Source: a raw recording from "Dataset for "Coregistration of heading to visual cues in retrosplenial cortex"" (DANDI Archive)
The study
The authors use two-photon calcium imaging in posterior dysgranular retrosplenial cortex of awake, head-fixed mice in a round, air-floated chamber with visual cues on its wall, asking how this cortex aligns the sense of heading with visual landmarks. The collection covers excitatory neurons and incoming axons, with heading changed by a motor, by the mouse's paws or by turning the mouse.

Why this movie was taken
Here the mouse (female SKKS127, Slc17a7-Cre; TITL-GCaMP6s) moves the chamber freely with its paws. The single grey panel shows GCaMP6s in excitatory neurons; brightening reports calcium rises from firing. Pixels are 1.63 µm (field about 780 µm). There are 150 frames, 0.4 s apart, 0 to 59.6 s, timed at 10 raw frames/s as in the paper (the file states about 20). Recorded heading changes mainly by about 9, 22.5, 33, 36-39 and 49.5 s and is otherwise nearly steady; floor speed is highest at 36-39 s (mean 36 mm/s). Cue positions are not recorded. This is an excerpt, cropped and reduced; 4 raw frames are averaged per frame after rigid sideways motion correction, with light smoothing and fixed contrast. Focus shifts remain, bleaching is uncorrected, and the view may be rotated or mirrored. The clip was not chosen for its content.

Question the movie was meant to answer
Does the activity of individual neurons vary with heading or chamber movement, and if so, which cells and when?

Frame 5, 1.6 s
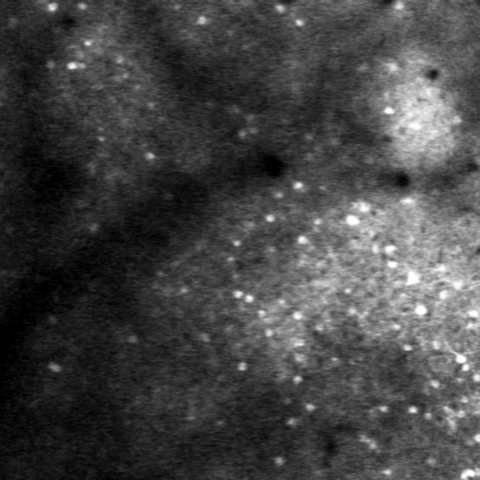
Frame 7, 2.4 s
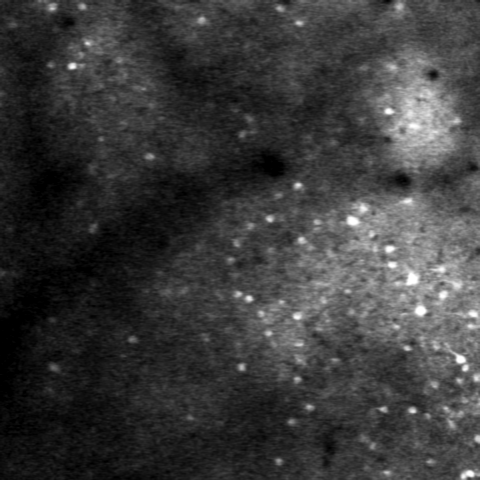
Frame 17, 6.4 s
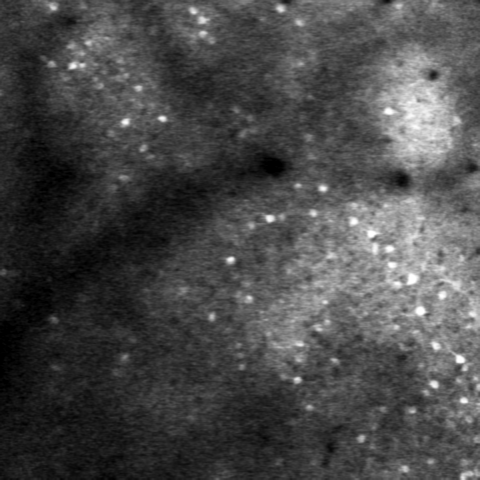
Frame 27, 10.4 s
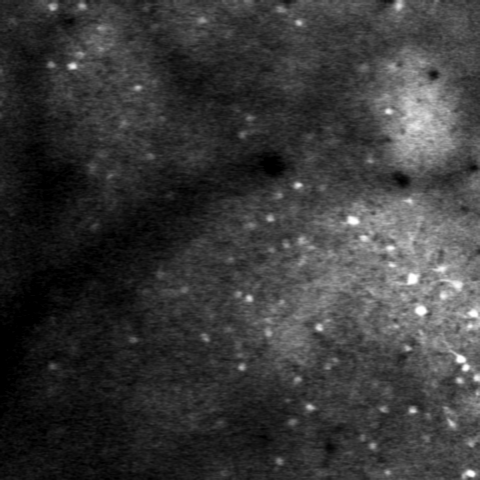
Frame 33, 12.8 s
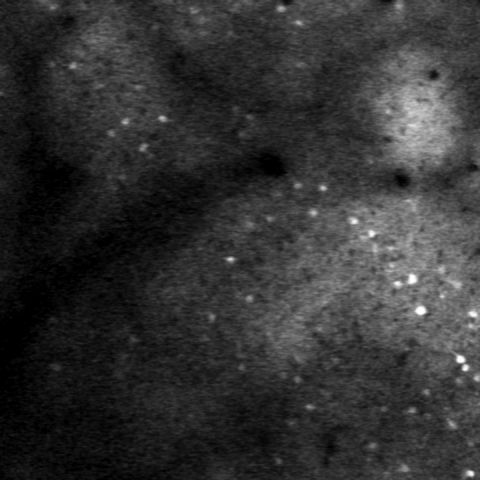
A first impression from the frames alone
One neuron is on in two long epochs, and its switches fall near recorded turns across both apparent depth states. Seen: the soma is clear at 1.6-6.8 s, weak around the 9 s turn, faint or absent in most sampled frames from 12.8 to 37 s, bright from 38.8-40.8 s to 49 s, and fading by 50.8 s. It is visible both in a turn-like view (2.4, 40.8 s) and in a resting-like view (4.8, 45.6-47.6 s). It is missing from resting-like views (15.6, 25.2 s) and turn-like views (23.6, 35.6 s) in between. A simple two-depth account does not predict this. Inference: a heading- or landmark-dependent neuron could do it if the large turn brought the mouse back. The noted changes of about 8, 20, 14 and 22 degrees total roughly the opposite of 75 degrees only if the large turn reversed the others, and the signs are not given. A slow internal state or a third depth could also explain it.

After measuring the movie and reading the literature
One neuron's two long active spells, headings differ
One mouse brain cell (1 cell, 1 movie) was truly active in two spells of roughly ten seconds or more, with the mouse facing directions about 130 degrees apart, so it had not simply turned back; one minute of film cannot say what drove the cell.

First, what is missing. The claim of a heading- or landmark-dependent neuron needs repeat visits to each heading, and this excerpt has one visit each. Tests that could be run did not support heading: one cosine p=0.95, two cosines p=0.42, plateaus p=0.057, and plateaus after depth regression p=0.17. Everything here concerns one neuron in one movie.

What is seen. A medium-sized soma between a constantly bright round cell and a cell with a curved process is bright for the first 10 s, decays after the first turn, is near its floor from about 13 to 32 s, is bright again from 39 to 49 s, and fades by 54 s. The first reader missed an intermediate stage from 32.4 s, when an irregular patch appears beside a bright process.

Could imaging have produced it? Averaging four raw frames and light smoothing cannot create epochs lasting ten seconds. Sideways drift is small (centroid within about 0.7 px in clear views, 1.7 px when faint). Saturation only flattens the peaks. Focus is the real threat. Using sensor-free dark structure, on and off rest windows match as well as off windows match each other, both field-wide (0.91-0.92 against 0.90-0.93) and within 65 px of the soma (0.90-0.92 against 0.88-0.94). The cell changes most of 332 spots in 3 of 3 rest contrasts. Against this, depth components explain 40% of the trace, and at 39-42 s the view is unlike any other and the signal disappears after depth regression. So the rest-view contrast is firm, but the onset of the second epoch is not. Excerpting limits what can be concluded about cause.

The reader's heading account needed the large turn to bring the mouse back. It did not: headings are 226-234 degrees in the first epoch and 3-6 in the second, with all larger turns one way. A single-peaked heading cell is unlikely. A two-peaked one is possible but unsupported.

Switches fall near turns (p=0.007), but so do those of 30% of 184 cells. Some cells share the pattern (8 spots against 0-6 by shift; r=0.38-0.70 after depth regression), so a shared slow state is a fair rival. After depth regression 11 of 69 cells pass the same two-epoch criterion, so this cell is not exceptional in having two long spells.

My reading (inference, about 65%) is ordinary sustained, variable firing with an unmeasured driver. The nearest opened paper, the source PMC10082791, already describes heading and two-peaked landmark cells here; PMC9761682 describes multidirectional ones in rats. Nothing beyond one example is new. The full recording, about twelve times longer, would settle it if these headings recur.

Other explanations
1. Single-peak heading cell with both epochs at one heading: about 5%. Headings differ by 130 degrees; one-cosine R2 0.12, p=0.95.
2. Landmark-type or multi-peaked tuning, lobes near 230 and 5 degrees: about 10%. Fits the order off at 253-269, partial at 291-330, on at 3-6, falling at 25. Against: two-cosine R2 0.33, p=0.42; depth-regressed heading test p=0.17; 130 is not the 180 degrees of paired cues.
3. Focus shift or third depth as the whole cause: about 5%. It does affect the trace (40% of variance) and may account for 39-42 s, but not for the matched rest windows, locally or field-wide.
4. Contamination by the curved-process cell: about 5% as main cause; probably inflates 32.4-37 s. It cannot make a round soma at rest.
5. Ensemble or shared slow state: about 10%. Evidence for it: 8 of 332 spots share the pattern (score >0.3) against 0-6 in 23 time shifts, and five partners keep r=0.38-0.70 after depth regression, one of them 508 px away. Against: partners were picked by correlation, slow traces correlate by chance, and they differ in shape.

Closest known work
Nearest opened: PMC10082791 (passages): same preparation; heading and landmark cells from many passes, deconvolved. Left as new: only one cell's time course in one minute, not a new class.
PMC9761682 (opened, passages): rat retrosplenial cells with two- or four-fold directional tuning matching room symmetry; freely moving, electrophysiology, so several preferred directions are already known.
PMC7438634 (opened, passages): mouse retrosplenial neurons with varied, stable locomotion and visual modulation; no two-epoch result.
PMC10686558 (abstract opening only): cortical history signals with diverse time constants; foraging task.
PMC7318612 (abstract only): axial motion artefacts, the depth rival.

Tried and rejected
Could not be run: repeat visits to the same heading, whole-session tuning, a depth stack, body or pupil state. All need data outside this excerpt.
- Same field in rec_16005734: no match above control.
- Frame-by-frame depth matching too noisy (neighbour similarity 0.2); window averages used, then a local version.
- Exponential decay fits failed. Half-decay 3.6 and 5.2 s; the 10-90% range over 180 cells is 1.6-4.4 s.
- One- and two-cosine heading models no better than shifts; plateau model p=0.057, after depth regression p=0.17.
- Turn-proximity test: nominal p=0.007 but shared by 30% of 184 cells.
- All p values concern a cell chosen after seeing the movie.

